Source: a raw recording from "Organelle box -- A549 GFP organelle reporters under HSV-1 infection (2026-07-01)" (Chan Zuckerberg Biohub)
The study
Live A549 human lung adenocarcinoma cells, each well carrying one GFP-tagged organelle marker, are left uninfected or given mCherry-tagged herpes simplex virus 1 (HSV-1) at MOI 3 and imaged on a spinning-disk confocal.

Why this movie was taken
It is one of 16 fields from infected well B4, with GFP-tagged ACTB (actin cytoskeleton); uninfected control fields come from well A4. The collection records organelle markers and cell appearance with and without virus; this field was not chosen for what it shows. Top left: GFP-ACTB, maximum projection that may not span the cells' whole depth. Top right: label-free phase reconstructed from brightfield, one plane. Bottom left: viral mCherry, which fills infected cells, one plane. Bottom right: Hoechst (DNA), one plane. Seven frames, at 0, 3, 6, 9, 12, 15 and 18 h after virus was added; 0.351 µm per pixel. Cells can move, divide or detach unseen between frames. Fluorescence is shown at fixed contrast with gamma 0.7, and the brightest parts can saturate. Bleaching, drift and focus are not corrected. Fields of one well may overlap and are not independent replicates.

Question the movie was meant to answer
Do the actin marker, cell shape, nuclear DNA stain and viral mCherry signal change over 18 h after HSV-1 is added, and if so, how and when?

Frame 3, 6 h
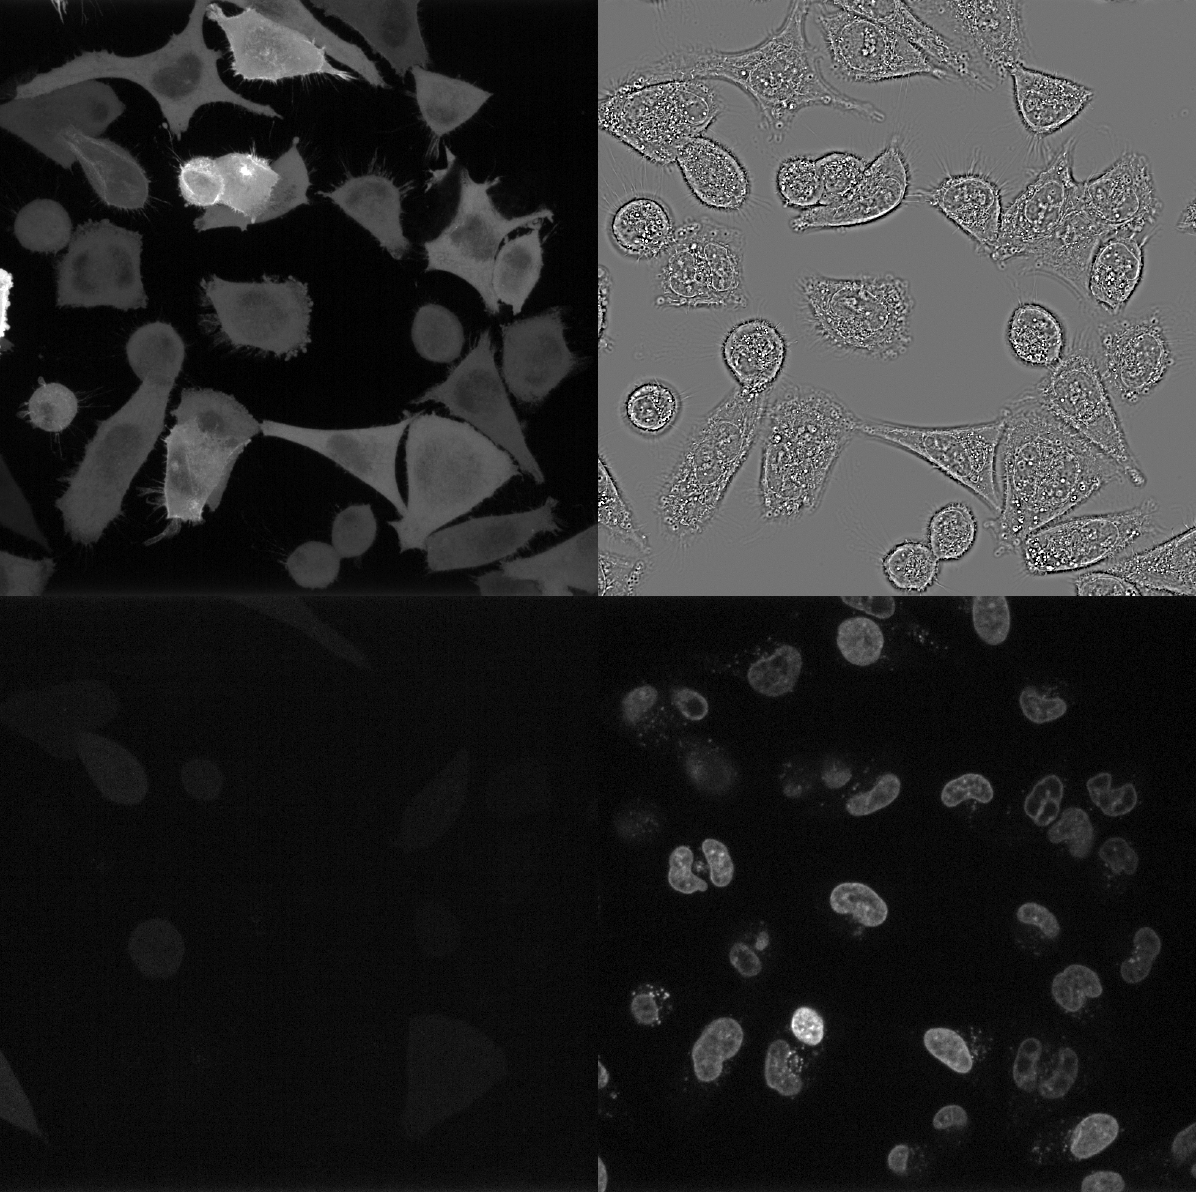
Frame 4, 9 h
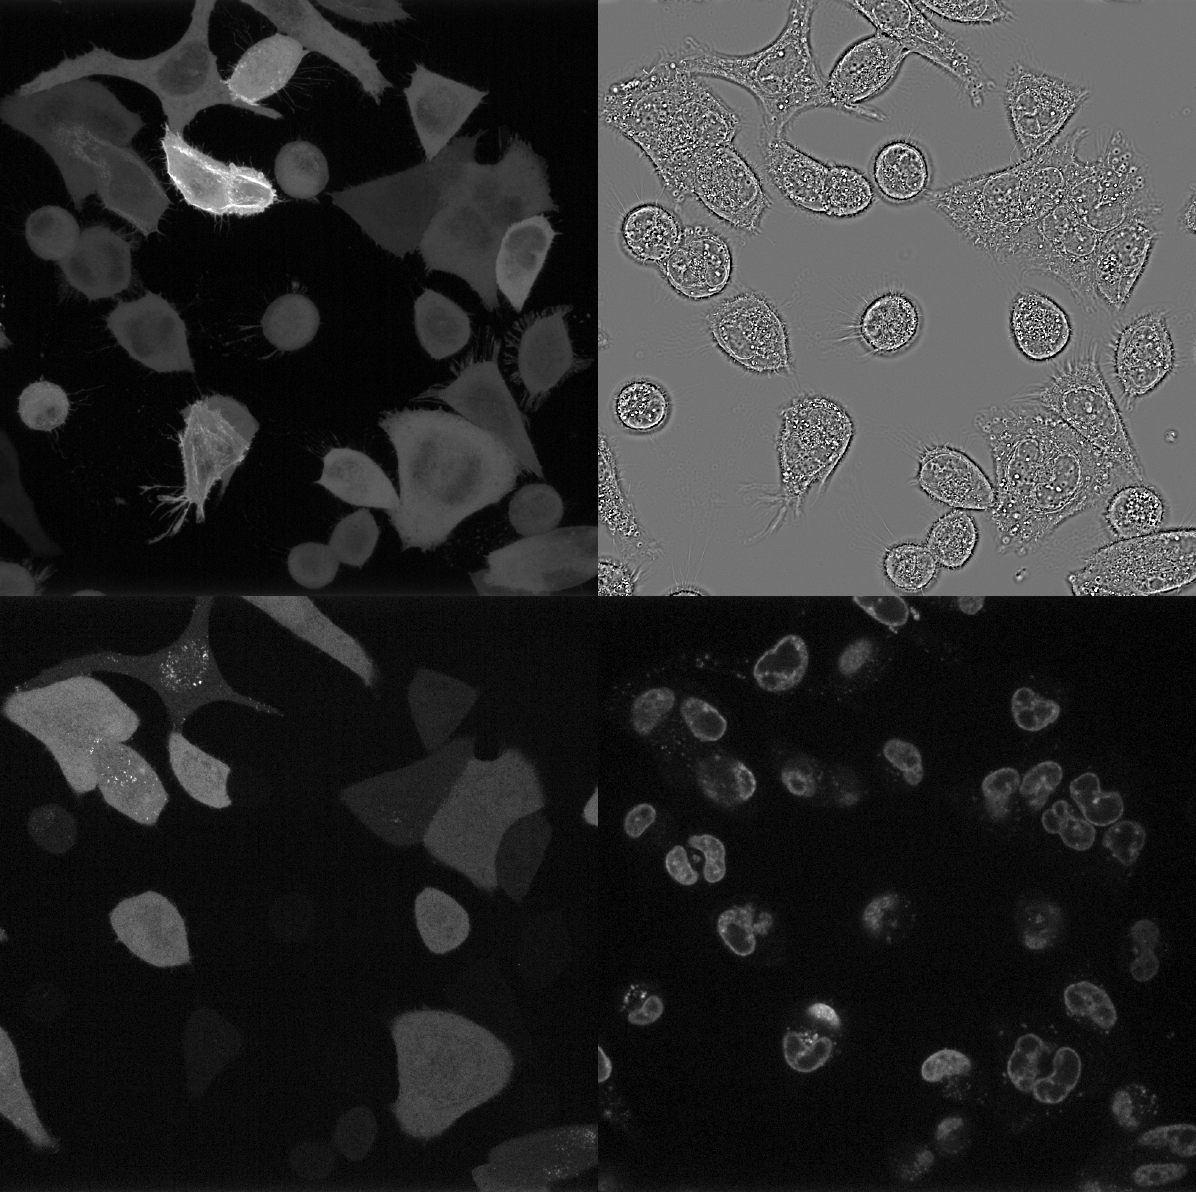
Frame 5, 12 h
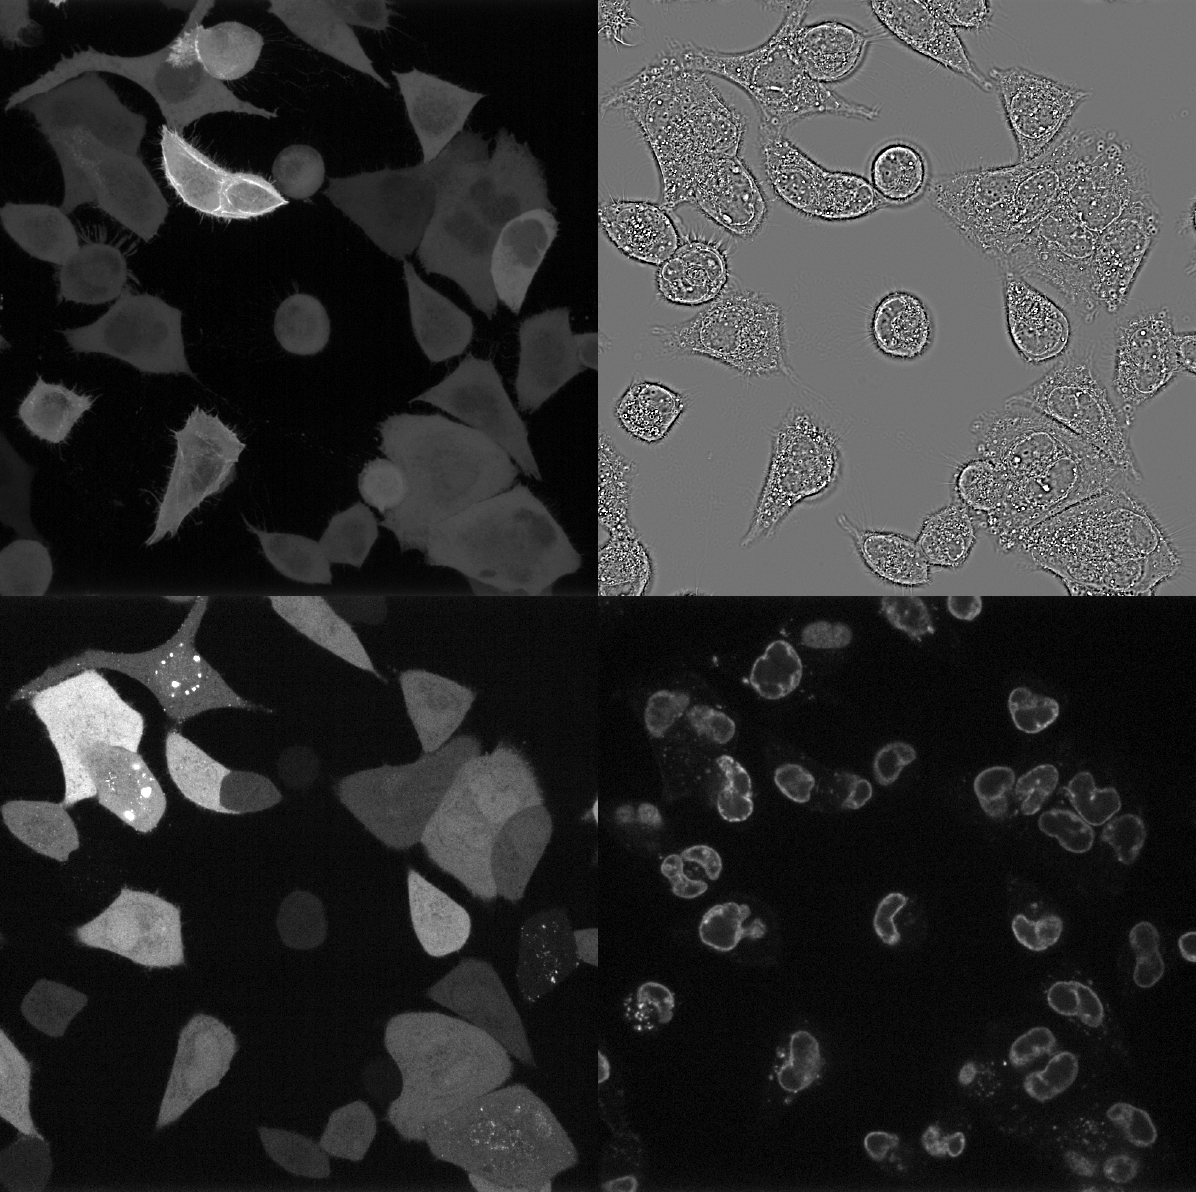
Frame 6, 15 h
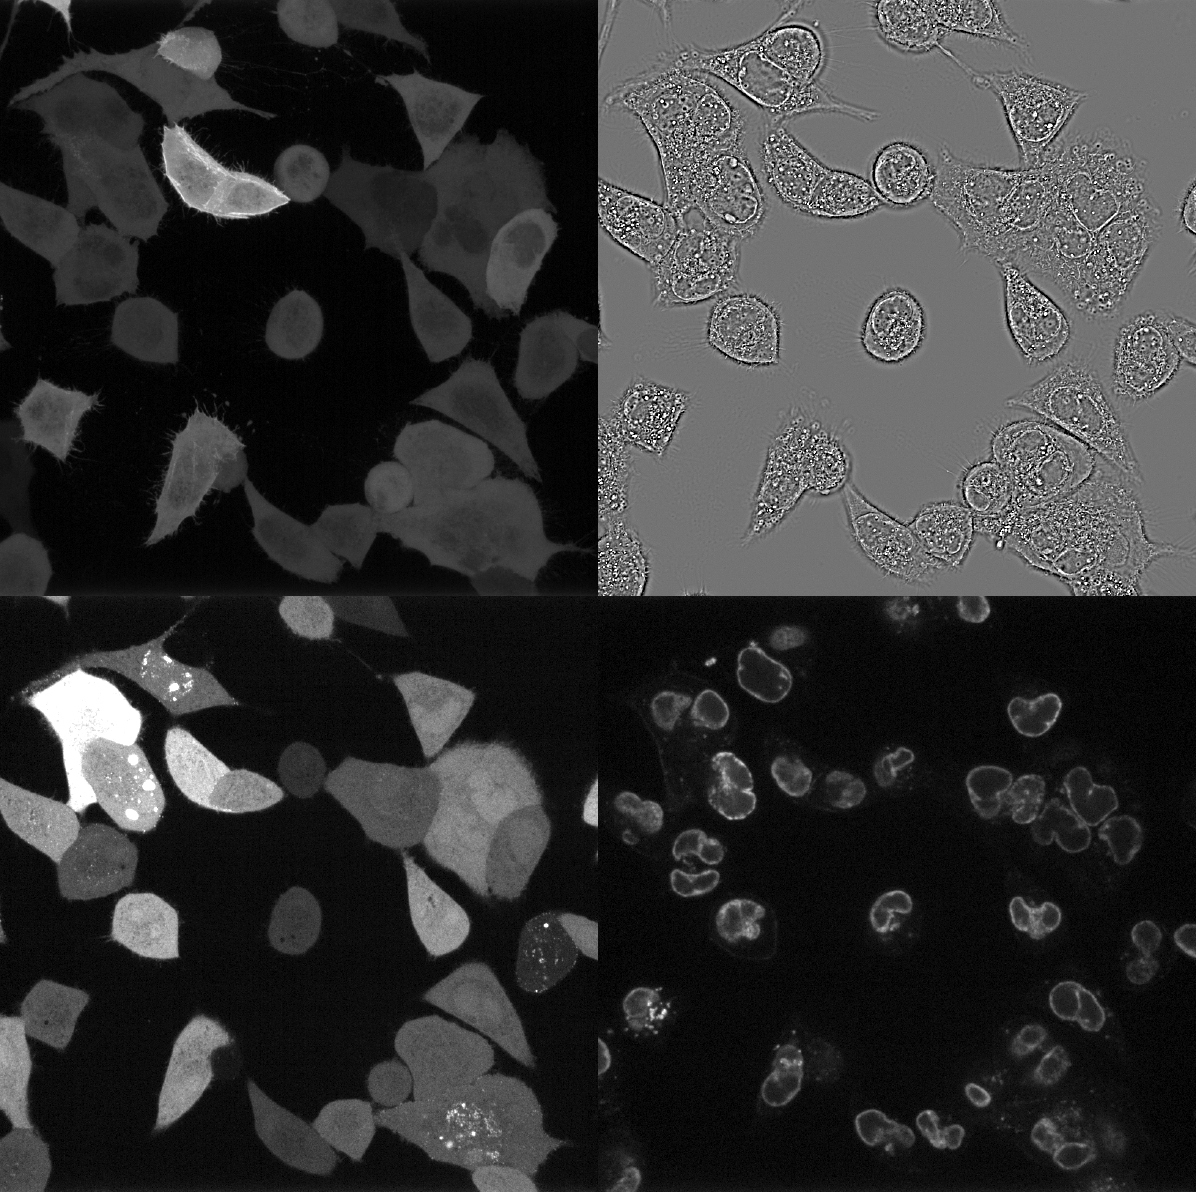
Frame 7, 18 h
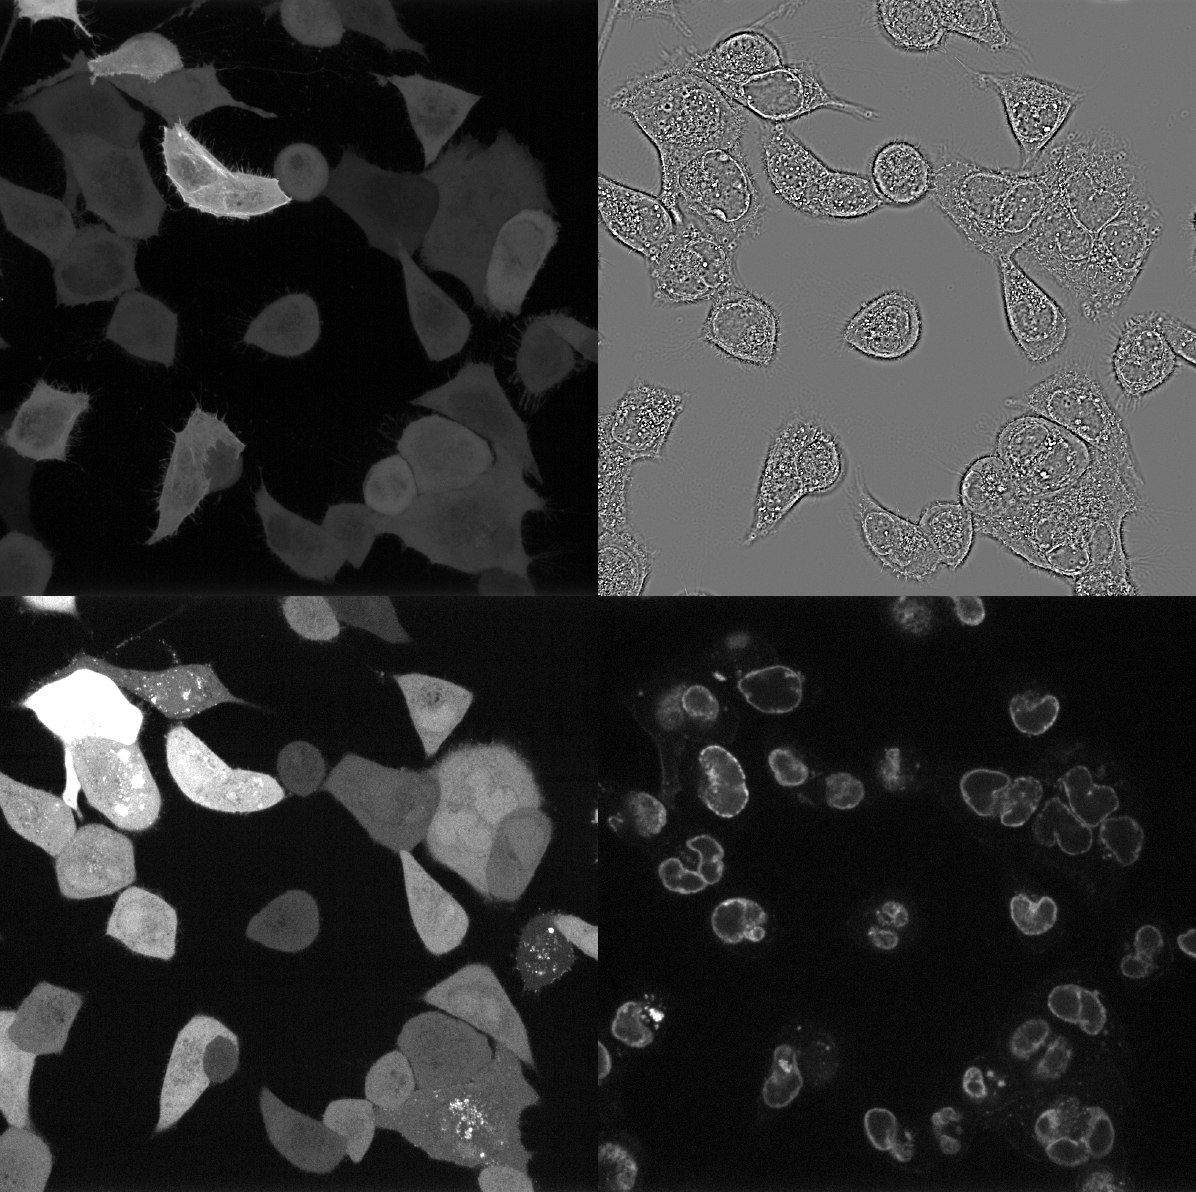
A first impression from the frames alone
Bright mCherry bodies form in only some cells, including cells with dim diffuse reporter. Seen: many fine mCherry puncta at 9 h become fewer, larger bodies by 12 to 15 h in the stellate cell and its neighbour, inside the Hoechst rim. The stellate cell and the right-edge cell have dim diffuse mCherry, while other much brighter cells fill evenly without obvious bodies. Inference: a simple concentration threshold does not explain them. Candidates are a tagged viral protein aggregating, condensates tied to replication compartments, or cells carrying a different viral variant. Saturation could hide bodies in the very brightest cell.

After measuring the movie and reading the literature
Bright viral bodies form in some infected cells
In 31 of 111 measured nuclei of herpes-infected cells the red viral label gathers into bright spots while others with as much label stay smooth; this resembles the known clumping of a tagged viral shell protein, but which protein carries the tag, if any, is unknown.

What cannot be tested comes first. The record does not name the mCherry construct, and there is no capsid stain, photobleaching or plaque purification. The bodies are seen; their cause is inferred.

Herpes simplex assembles its capsids in the nucleus, so a clustered viral label can show what it is attached to. Here mCherry fills infected cells, but in some it also collects in bright bodies. At 18 h, 31 of 111 mCherry-positive nuclei in four infected fields had at least three; no nuclear region in two uninfected fields did (0 of 315). My first detector counted 25 and missed one of the cells named by the first reader, because its bodies filled the background window.

The named pattern is partly general. The stellate cell goes from 20 small bodies at 9 h to 11 larger ones at 15 h, but shows 27 smaller at 18 h; the neighbour's and right-edge cell's numbers do not show the same clear coarsening. The first two cells' bodies are inside the Hoechst rim, the right-edge cell has both kinds, and most in the lower-right cell are cytoplasmic.

The claim I keep is narrow: below diffuse level 700, punctate and smooth nuclei do not differ in diffuse signal (30 versus 69, p = 0.78). Pasted bodies were recovered in 66 of 69 smooth nuclei tested there, but in 3 of 11 above it, so nothing is claimed for the brightest. This argues against a simple threshold on total mCherry, not on the protein that aggregates. Bright nuclei at 9 h often stay smooth (21 of 32; 16 of 25 excluding the brightest), but later formation also occurs, so stage is not excluded.

Could processing produce this? The mCherry is a single slice, not a projection, so bodies can leave focus and counts are minima; the nucleus mask is also one slice, and overlapping cells can mix. Gamma was inverted, but saturation, reduced image size and 3 h gaps limit sizes and tracking. None would create bodies in mCherry alone in infected cells.

The nearest known work is PMC3432071, where tagged VP26 gives nuclear flecks, aggregates and cytoplasmic capsids in a time-dependent fraction of nuclei. PMC4664988 shows the like for PRV, including mCherry, and reports adaptive variants. I put a VP26-like fusion at 55%. Against it: the record's description, few measured cytoplasmic spots (7 of 23 punctate nuclei; 7 of 70 smooth), lower aggregation of red tags in print, and no firm link to DNA margination.

What is left as new is small: live A549 cells and the per-nucleus comparison with diffuse signal, in one well. Its practical use is as a warning that this reporter is not always a uniform cell fill.

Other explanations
1. Mixed stock (fusion plus free-mCherry or adapted virus), about 20%; it can coexist with the best explanation. For: no dependence on diffuse level; mixed plaques in PRV VP26 fusions. Test needed: plaque purification; cannot be run.
2. Free mCherry partitioning into viral or host condensates, about 15%. For: the record's description, strong diffuse signal, and few cytoplasmic spots. Test needed: construct identity, ICP8/PML stain, FRAP; cannot be run.
3. Infection stage alone, about 10%. For: punctate nuclei rise 11/86 to 25/111; 7 of 19 linked nuclei negative at 9 h became punctate later. Against: of the brighter 32 of 64 nuclei at 9 h, 21 never scored; restricted to those below 700 at 18 h, 16/25 never scored. Not excluded: 18 h may be too short, and mCherry level is not stage.
4. Lysosomal or autofluorescent spots: possible for the juxtanuclear spots of the lower-right cell, which lie near faint Hoechst dots; unlikely for nuclear bodies (0/315 control regions).
5. Display or imaging artefact: see full report; unlikely for the existence of bodies, relevant to their size and counts.

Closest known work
Nearest, PMC3432071 (opened): tagged HSV-1 VP26. Same: nuclear flecks and large aggregates in a time-dependent fraction of nuclei, with cytoplasmic capsids; a GFP-VP26/gD-mRFP strain had aggregates in 25% of nuclei at 6 h and 70% at 10 h, mRFP-VP26 fewer. Differs: fixed Vero cells, MOI 10, known tag. Left as new: live A549 cells, and the comparison of bodies with diffuse level per nucleus, which I did not see in the parts read.
PMC4664988 (opened): review with new PRV VP26 fusions including mCherry. Same: 'assemblons', individual capsids, adaptive variants. Differs: PRV in PtK2 cells, known fusion; links aggregation to expression and dimerisation, which diffuse level here does not reproduce.
PMC12716837 (opened in part): eYFP-VP26 capsids in nucleus, cytoplasm and between cells; frozen U2OS, not about aggregates.
PMC2913958 (abstract only): mutant VP26 and nuclear capsid aggregates.
PMC6570482, PMC5676043 (abstracts only): single-cell HSV-1 heterogeneity.

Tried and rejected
- First detector: 15-px window missed the named neighbour; replaced by 25 px for headline counts. Time course and links remain 15-px counts and so are low.
- Bleed-through: GFP 0.98, Hoechst 0.94.
- Margination: 15-px rim/core 1.12 versus 0.98, p = 0.08; 25-px 1.06 versus 0.98, p = 0.38; 9/24 strongly marginated versus 13/54 not. Not established.
- Nuclear size: p = 0.03 with 15 px, p = 0.06 with 25 px. Not kept.
- Rim preference: depth ratio 1.05. Not kept.
- Edge and cytoplasmic spots as a class: 7/23 versus 7/70, median 0. Kept only as seen in individual cells.
- Field overlap: strongest broad match was false.

